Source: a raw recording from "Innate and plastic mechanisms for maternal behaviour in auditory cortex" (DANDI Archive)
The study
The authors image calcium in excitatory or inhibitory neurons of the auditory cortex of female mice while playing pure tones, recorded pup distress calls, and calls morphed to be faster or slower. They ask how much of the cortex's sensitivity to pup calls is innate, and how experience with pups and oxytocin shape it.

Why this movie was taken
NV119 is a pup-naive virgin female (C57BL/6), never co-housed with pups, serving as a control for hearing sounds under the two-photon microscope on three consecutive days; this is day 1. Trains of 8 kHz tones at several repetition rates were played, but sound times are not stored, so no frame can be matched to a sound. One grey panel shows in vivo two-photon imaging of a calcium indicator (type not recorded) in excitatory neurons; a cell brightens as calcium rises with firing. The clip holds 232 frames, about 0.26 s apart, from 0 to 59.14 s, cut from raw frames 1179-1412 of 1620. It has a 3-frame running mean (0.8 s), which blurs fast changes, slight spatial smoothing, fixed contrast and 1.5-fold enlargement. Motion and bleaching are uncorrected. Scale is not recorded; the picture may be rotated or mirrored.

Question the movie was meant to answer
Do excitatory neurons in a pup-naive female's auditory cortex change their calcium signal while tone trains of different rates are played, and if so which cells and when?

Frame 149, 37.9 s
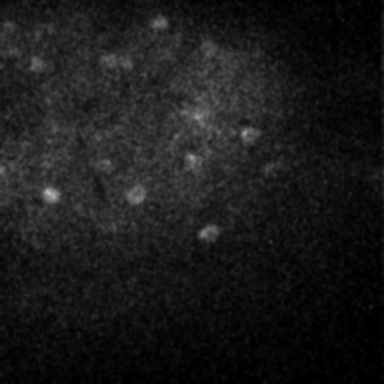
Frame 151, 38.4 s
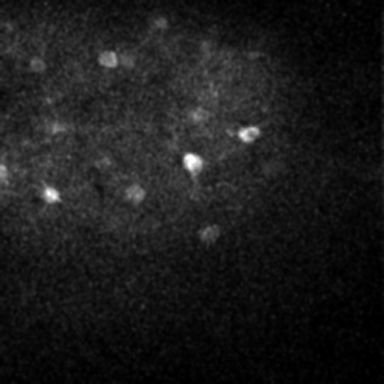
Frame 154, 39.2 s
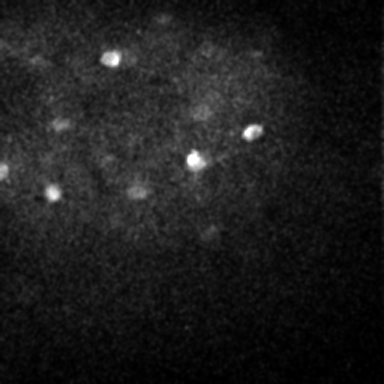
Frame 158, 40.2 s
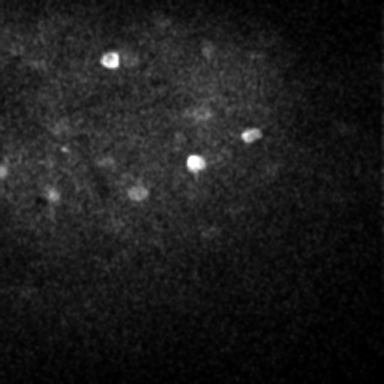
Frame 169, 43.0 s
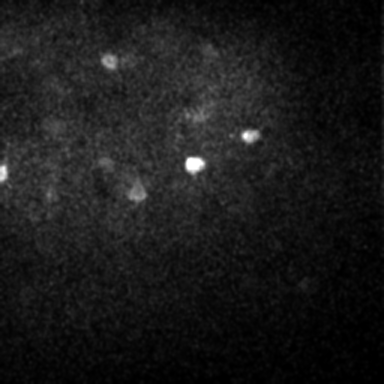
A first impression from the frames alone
The tissue sits displaced for over ten seconds, matching the high-activity epoch and weakening the steady-cell control. Seen: from about 38 s the somata sit up to roughly a quarter of a cell's width from their earlier positions. They stay partly offset through about 50 s and are mostly back by 51 to 55 s. This is also when the rounded neuron is saturated and the active touching neuron has its largest rises. By eye, the steady bright neuron and its dimmer neighbour look weaker during much of this period than before 35 s, contrary to the summary's claim that the steady neuron keeps its level throughout. Inference: a posture or arousal change may both displace the brain and raise firing, or the new section may favour some cells. The separate rises and falls of individual cells within the epoch still point to firing.

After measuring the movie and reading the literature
Brain image shifts as some neurons burst
While several neurons in a mouse's auditory cortex lit up, the imaged tissue also slid by up to a third of a cell's width and did not fully slide back, but after realignment the supposedly steady cell kept its average brightness, so the slide is mainly a measurement hazard, perhaps marking a movement that nobody recorded.

Three tests this finding needs cannot be run: no behaviour record, no sound times and no depth stack exist here. Cause is therefore untested. One test that could be run, coupling of shift and activity in other movies, came out against a general link.

The first reader saw tissue displaced during the busiest stretch and worried that the 'steady' control cell had dimmed. The displacement is real. Registering the background with active cells masked shows a near-rigid shift from about 37.6 s, peaking near 6 pixels, a third of a soma, at 39.4 and 48 s. At the end 1.75 pixels remain, so recovery was overstated. A three-frame average cannot create an offset this long, although it blurs fast motion.

The dimming is mostly a measuring error. After alignment the steady neuron holds 0.99 of its earlier brightness across the epoch, with dips of 7-10% near the motion peaks; its dim neighbour falls 27% for about two seconds and recovers. Unaligned windows give false falls of up to 25% and 41%. The control survives on average, with caution at the peaks.

Does the shift manufacture the activity? Of 13 somata, 7 rise beyond 10 SD. At matched positions, 4 of those 7 remain more than 5 SD above early frames, while the steady and dim cells do not change; the other 3 had largely decayed and are not tested. No early frame matches the 3-6 pixel peaks. Within the epoch, 4 of 4 cells tested differ strongly at nearly one position, in pairs picked as extremes. So the large rises are very probably firing. A slight section change is still likely: background texture matches less well than simulated blur explains, and position slightly exceeds chance as a predictor in several cells, the steady one included. Errors of 5-25% are possible.

I favour a movement or arousal episode that moved the brain while cells fired, at only 55%. Counts limit it: in this movie 2 of 6 bursts carry a 2-pixel shift; elsewhere 2 of 33 do. NV103 alone has a similar step with a lasting offset and a burst, and its larger burst has none. Two cells here begin rising before the main shift, though after a small precursor. A chance mechanical disturbance stays at 30%.

The record says the videos are unaligned; the paper could not be opened. Locomotion-linked brain shift (PMC5327464) and twitch-linked firing in auditory cortex (PMC13326863) are published. Nothing new in principle remains: align before measuring, and do not read the shift as proof of behaviour.

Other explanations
1. New optical section creates the rises: about 3% as the main cause; about 75% that a slight depth or tilt change adds cell-specific errors of 5-25%. For: texture match falls beyond simulated blur; two weak cells change in opposite directions (0.90 and 1.11); position alone fits the epoch traces slightly better than 95% of circular shifts for 4 of 8 cells (steady 0.33 vs 0.28, left touching 0.42 vs 0.39, right-hand 0.31 vs 0.30, rounded 0.31 vs 0.31 about equal). Against: matched-position counts, separate timing of cells, steady cell flat on average. Depth was not measured, and activity-related neuropil change could also lower texture match.
2. Chance coincidence of a mechanical disturbance (stage, head fixation, immersion water) with a spontaneous or tone-driven burst: about 30%. For: only two excursions, most bursts shift-free, shifts and drift in EV27 and NV32 without matching bursts. Against: new risers at each excursion in this movie.
3. Tones evoke both movement and firing: a subtype of the main reading, untestable without sound times. NV103's similar direction and raw time (about 8 s apart) is a weak hint only.
4. Dilation or swelling moves the tissue after firing: about 5%. Against: the shift develops within about 2 s together with the burst; not excluded for the slow tail.
5. Registration error: about 1% (masking, agreement of halves, synthetic shifts).

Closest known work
Nearest opened: PMC5327464 (passages): in awake head-fixed mice lateral brain motion, extracted by registration, is tightly linked to locomotion onset (median 1.8 um in runs). Same: image shift measured by registration. Differs: hippocampus, behaviour recorded. PMC13326863 (passages): brief whisking with whole-body twitches, spontaneous or tone-triggered, represented in a subset of excitatory layer 2/3 auditory cortex neurons. Same: area and cell class. Differs: behaviour recorded, brief events, image shift not the subject in the passages read. PMC7318612 (passages): locomotion-linked axial shifts alter intensity in small structures, while larger ones change relatively little. PMC4318346 (passages): running shifts at 4 Hz corrected by frame registration. PMC9905016 not opened (abstract). Left as new: nothing of principle; only the size and duration of the shift in this particular recording.

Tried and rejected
Registration error. Motion blur as cause of lower texture match. Lasting loss of the steady cell. Shift as cause of the main rises (matched position). General coupling of shift and activity in the dataset: came out negative, 2 of 33 bursts. Processing of the clip: the 3-frame mean blurs motion and timing by 0.8 s and may contribute to dips at fast motion, but cannot make an offset lasting over 20 s; smoothing, fixed contrast and 1.5x enlargement cannot shift tissue; saturation clips only active cells and so understates their rises. Excerpting matters: only 232 of 1620 raw frames were seen, so whether such shifts recur in this recording is unknown. Not testable: behaviour, sound locking, depth. Pup-experience meaning: untestable with one movie.

